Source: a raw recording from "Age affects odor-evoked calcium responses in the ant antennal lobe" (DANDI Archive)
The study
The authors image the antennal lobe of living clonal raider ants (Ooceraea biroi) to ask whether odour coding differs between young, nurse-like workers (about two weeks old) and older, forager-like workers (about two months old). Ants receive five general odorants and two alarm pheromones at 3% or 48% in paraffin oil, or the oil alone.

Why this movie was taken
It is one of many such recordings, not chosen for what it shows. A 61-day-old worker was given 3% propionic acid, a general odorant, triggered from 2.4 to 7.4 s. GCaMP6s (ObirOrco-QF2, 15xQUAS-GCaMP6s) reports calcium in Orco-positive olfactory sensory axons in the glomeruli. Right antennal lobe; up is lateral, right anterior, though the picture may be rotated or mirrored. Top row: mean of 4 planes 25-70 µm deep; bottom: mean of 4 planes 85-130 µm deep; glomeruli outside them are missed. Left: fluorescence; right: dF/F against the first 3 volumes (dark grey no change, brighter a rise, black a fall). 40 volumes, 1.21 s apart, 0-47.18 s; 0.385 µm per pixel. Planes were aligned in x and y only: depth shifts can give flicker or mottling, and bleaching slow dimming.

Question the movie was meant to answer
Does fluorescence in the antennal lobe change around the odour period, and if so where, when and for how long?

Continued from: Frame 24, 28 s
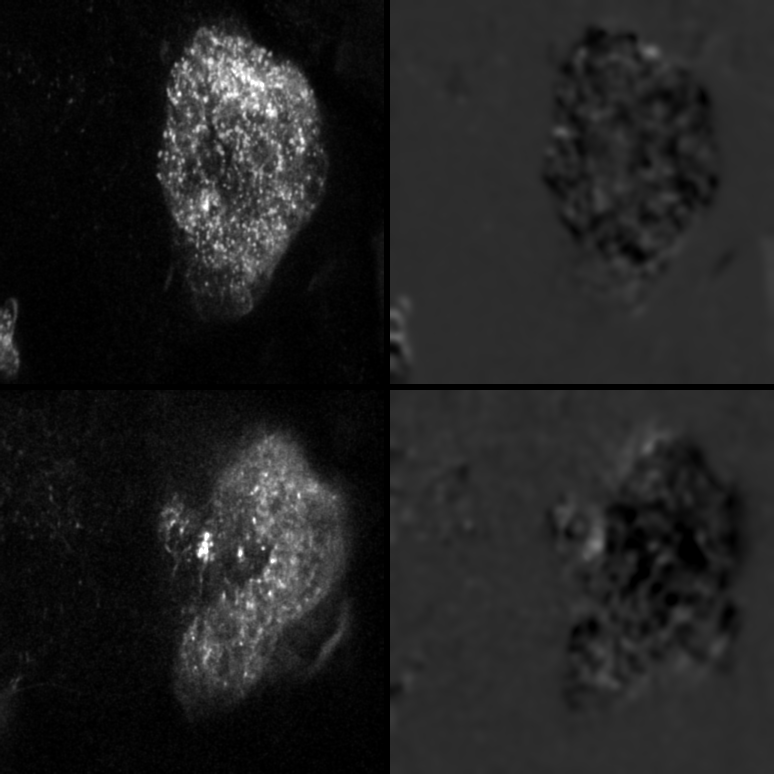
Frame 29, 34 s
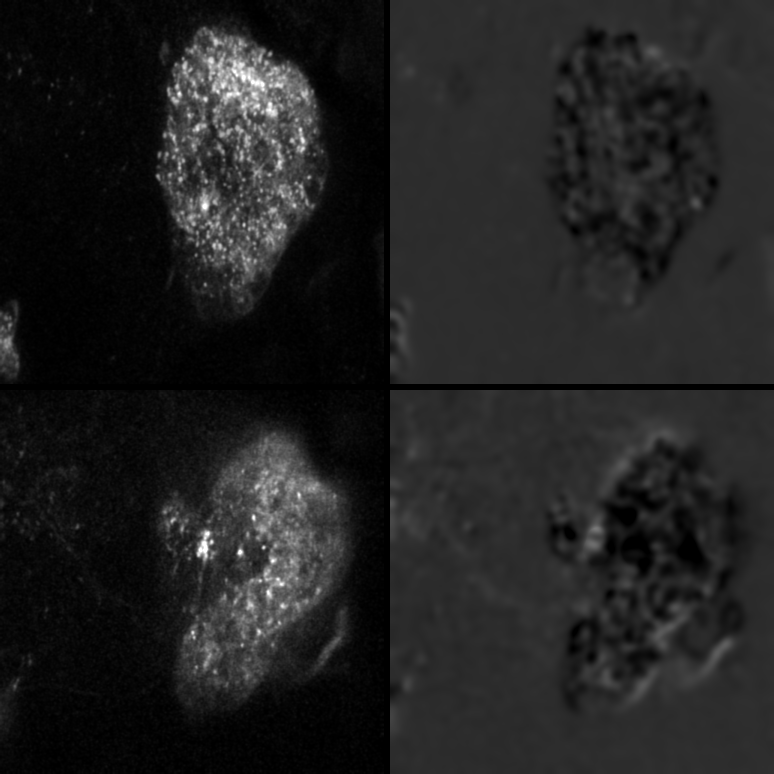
The Orco-positive axon terminals still show no new odour-timed activity almost 27 s after propionic acid was due to end, and the lobe appears to be settling into a displaced position. The strip rose in the deep planes at 30 s and stayed raised through 34 s. By then thin rises trace the deep lobe's upper near border and the lower border facing the strip, while its interior and outer flank are darker. Such edge-following lines suggest the lobe's outline has shifted or tilted relative to baseline, rather than glomeruli being activated.

The compact deep-lobe falls persist with little change in position, so lasting loss of bright varicosities from the planes, probably with some bleaching, remains likelier than sustained silencing. The shallow falls keep easing and returning.

The candidate axon patch weakened at 30 and 33 s, when the neighbouring cluster darkened, but partly recovered at 34 s with the cluster still dark. Movement therefore contributes, though neither a simple paired shift nor a slow calcium decay fits well.

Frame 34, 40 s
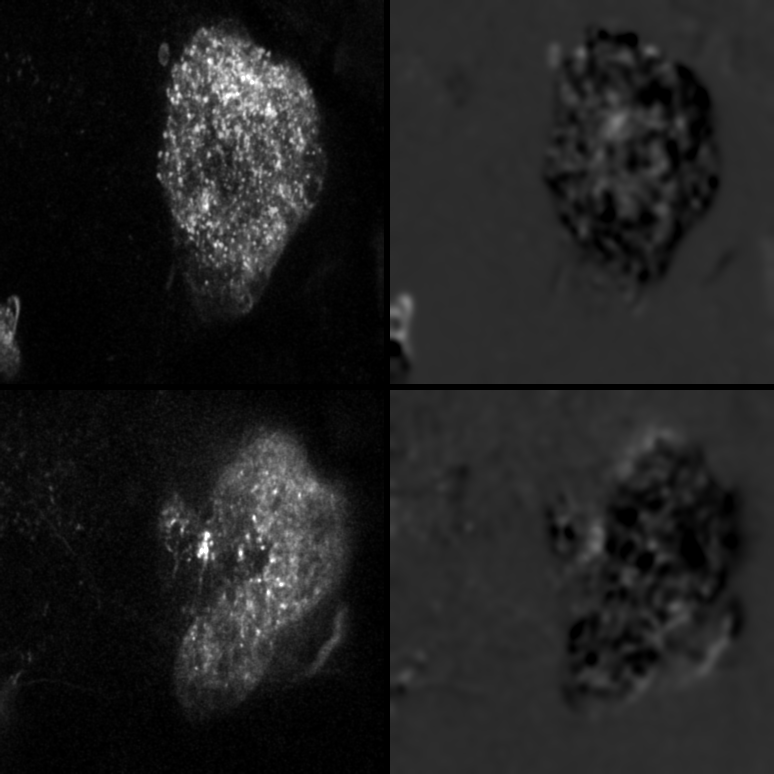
The Orco-positive axon terminals show no new odour-timed activity about 33 s after propionic acid was due to end, and the brain is still moving. The strip fell at 35 and 39 s in the deep planes, each time appearing in the shallow ones, and returned between, so my 34 s idea that the lobe was settling was premature. The lobe may instead be oscillating around a slowly drifted position, which would explain why its compact falls persist through these swings.

The candidate axon patch brightened at 36 s, was weak at 38-39 s and partly recovered by 40 s. Such late, irregular changes favour displacement, perhaps with spontaneous calcium, over a prolonged odour response.

In the shallow neuropil, the upper-central patch is raised again at 40 s. A small oval profile beside the lobe and a loop of tissue at the field's far edge are also more prominent, while the lobe's tip and outer flank are dark. New tissue entering the planes is therefore likelier than a glomerulus switching on.

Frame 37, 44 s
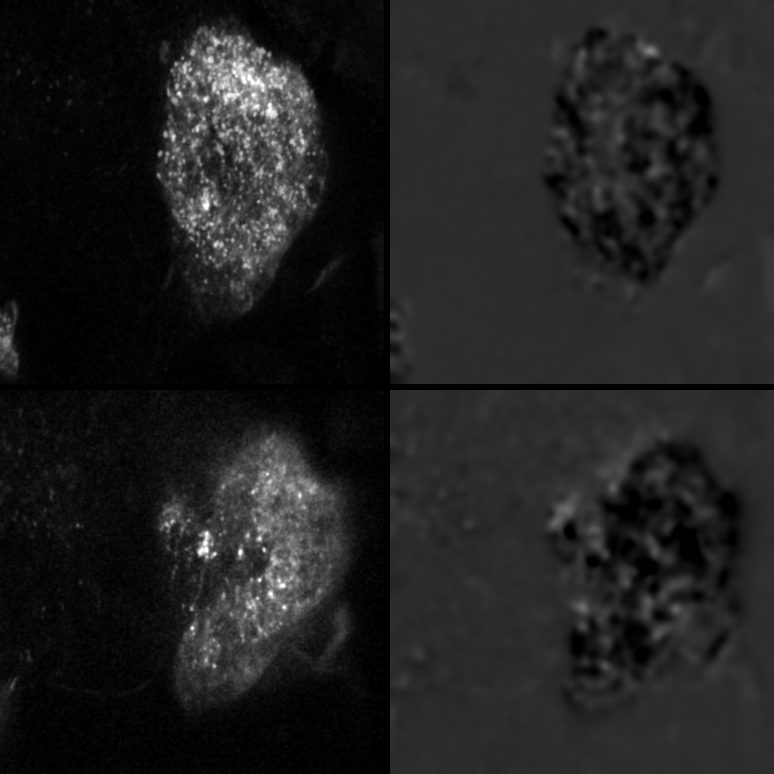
The Orco-positive axon terminals show no new odour-timed activity about 36 s after propionic acid was due to end, and one more depth shift rearranges what is sampled. The strip stayed raised in the deep planes through 42 s, then fell there and reappeared in the shallow ones by 44 s.

The candidate axon patch was still moderately raised through 42 s and weakened in that same step, while a dark spot just below it deepened and the top of the neighbouring cluster rose by about a quarter. These opposite local changes would fit a shift, but the patch does not follow the strip: it was weak at 38 s with the strip raised and at 39 s with the strip down. The patch's late swings are therefore unexplained, by displacement not seen in the strip or by spontaneous calcium. The cluster's rise could likewise be tissue entering the planes or calcium entering its terminals.

The upper-central shallow patch lasted from 40 to 42 s, then disappeared as the small oval profile beside the lobe faded. A glomerulus could be spontaneously active for that long, but their joint disappearance favours displaced tissue. The deep lobe's compact falls persist, consistent with lasting drift, perhaps with bleaching.

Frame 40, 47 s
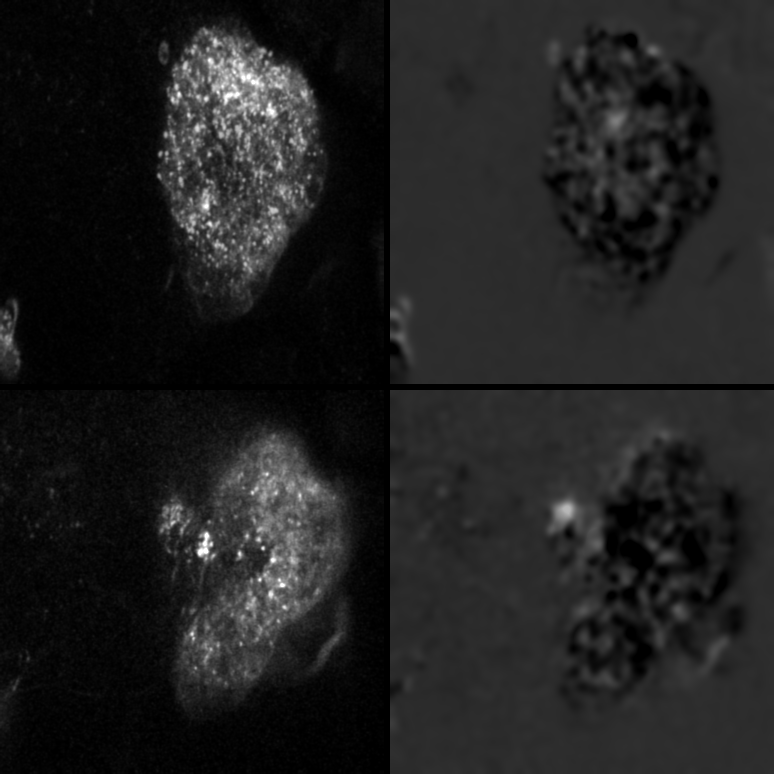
A small group of Orco-positive axon terminals, at the top of the small cluster, ends the recording with the clearest local rise of the movie. It strengthened abruptly at 45 s, about 37 s after propionic acid was due to end, so it is unlikely to be an odour response. The patch is about 10 µm across and stays about 50-70% above baseline through 47 s, while the strip swings from a strong fall to a weak rise in the deep planes. It fills a glomerulus-like shape, the fine fibres below the cluster do not change, and the dark spot beneath it eases while the rise stays, so it is not a simple paired shift. Spontaneous calcium in terminals of one small glomerulus is therefore the likelier cause; a local tilt that brings in brighter tissue is still possible. The earlier candidate patch is only faintly raised.

In the shallow neuropil, the upper-central patch returned together with the small oval profile, again pointing to displacement.

Overall, no sampled glomerulus shows a convincing odour-timed response; the rise of bright axons from about 6 to 12 s remains ambiguous. A weak response could be hidden by movement, and terminals outside these planes or without Orco would be missed.

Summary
In this lobe, GCaMP6s sits in the axon terminals of Orco-positive olfactory sensory neurons, whose cell bodies lie in the antenna. Spikes evoked by an odour should admit calcium into terminals sharing a receptor and brighten a glomerulus-sized patch. The terminals showed resting fluorescence throughout, with dense puncta in the shallow neuropil and brighter, sparser ones in the deep lobe. Before the trigger (0-2 s), the strip beside the lobe already changed at both depths, so the brain was moving. One compact patch of bright axons or varicosities beside the deep lobe was about 10% above baseline at the trigger, climbed from 6 s, held near 30% from 7 to 12 s, eased to about 20% by 16 s and then varied irregularly until 42 s. Compact falls in the deep lobe deepened gradually from about 5 s to roughly 30% by 19-21 s and stayed, probably through drift, perhaps with bleaching. At 45-47 s the top of the small cluster brightened by 50-70%, long after the odour.

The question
The movie answers this only partly. Fluorescence changed around the odour period, but no sampled glomerulus responded convincingly. The best candidate is the patch between the deep lobe and small cluster, about 30% above baseline from 7 to 12 s. Its onset and slow decline could fit an odour response: in a young ant given 48% ethylpyrazine with the same trigger, glomeruli also began to brighten at 6-7 s, and they stayed bright for more than 10 s after the odour. There, however, most of the deep lobe lit up as distinct glomeruli; here a small patch changed, dim tissue outside the lobe brightened in the same seconds, and the patch rose again later without an odour pulse. In another 3% propionic acid trial of this same ant, the matching puncta showed no sustained rise through 15 s and brightened only from about 17 s. That argues against a reliable propionic acid response, although the depth sampled may differ. Two other ants of the same age showed no clear glomerular response to 3% propionic acid either. A weak response could be masked by movement, and neurons without Orco or unsampled glomeruli would be missed. Without an oil control, these trials cannot show insensitivity.

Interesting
1. The top of the small cluster was probably spontaneously active at 45-47 s. Confidence is moderate: the rise is about 10 µm across, lasts three volumes while the strip swings, and far exceeds what the surrounding tissue's movement predicts, but a local tilt is not excluded. Repeated odour-free recordings with a calcium-insensitive red marker in the same axons would separate calcium from movement.

2. The brain moves repeatedly in depth, as the strip's swings show. I am fairly sure of the motion, but not its cause; muscle contraction or haemolymph pumping is a guess. Faster imaging alongside video of the body and a recording of heart activity could test this.

3. The deep lobe's compact falls build up slowly from about 5 s and outlast the strip's swings. They could reflect lowered resting calcium in some terminals, perhaps through reduced spontaneous firing, but drift and bleaching are likelier; by the end the deep lobe as a whole is also about 12% dimmer and the shallow neuropil about 8%. Oil-only and no-stimulus trials, with three-dimensional alignment to a structural marker, would show whether the falls depend on odour and stay within glomeruli.

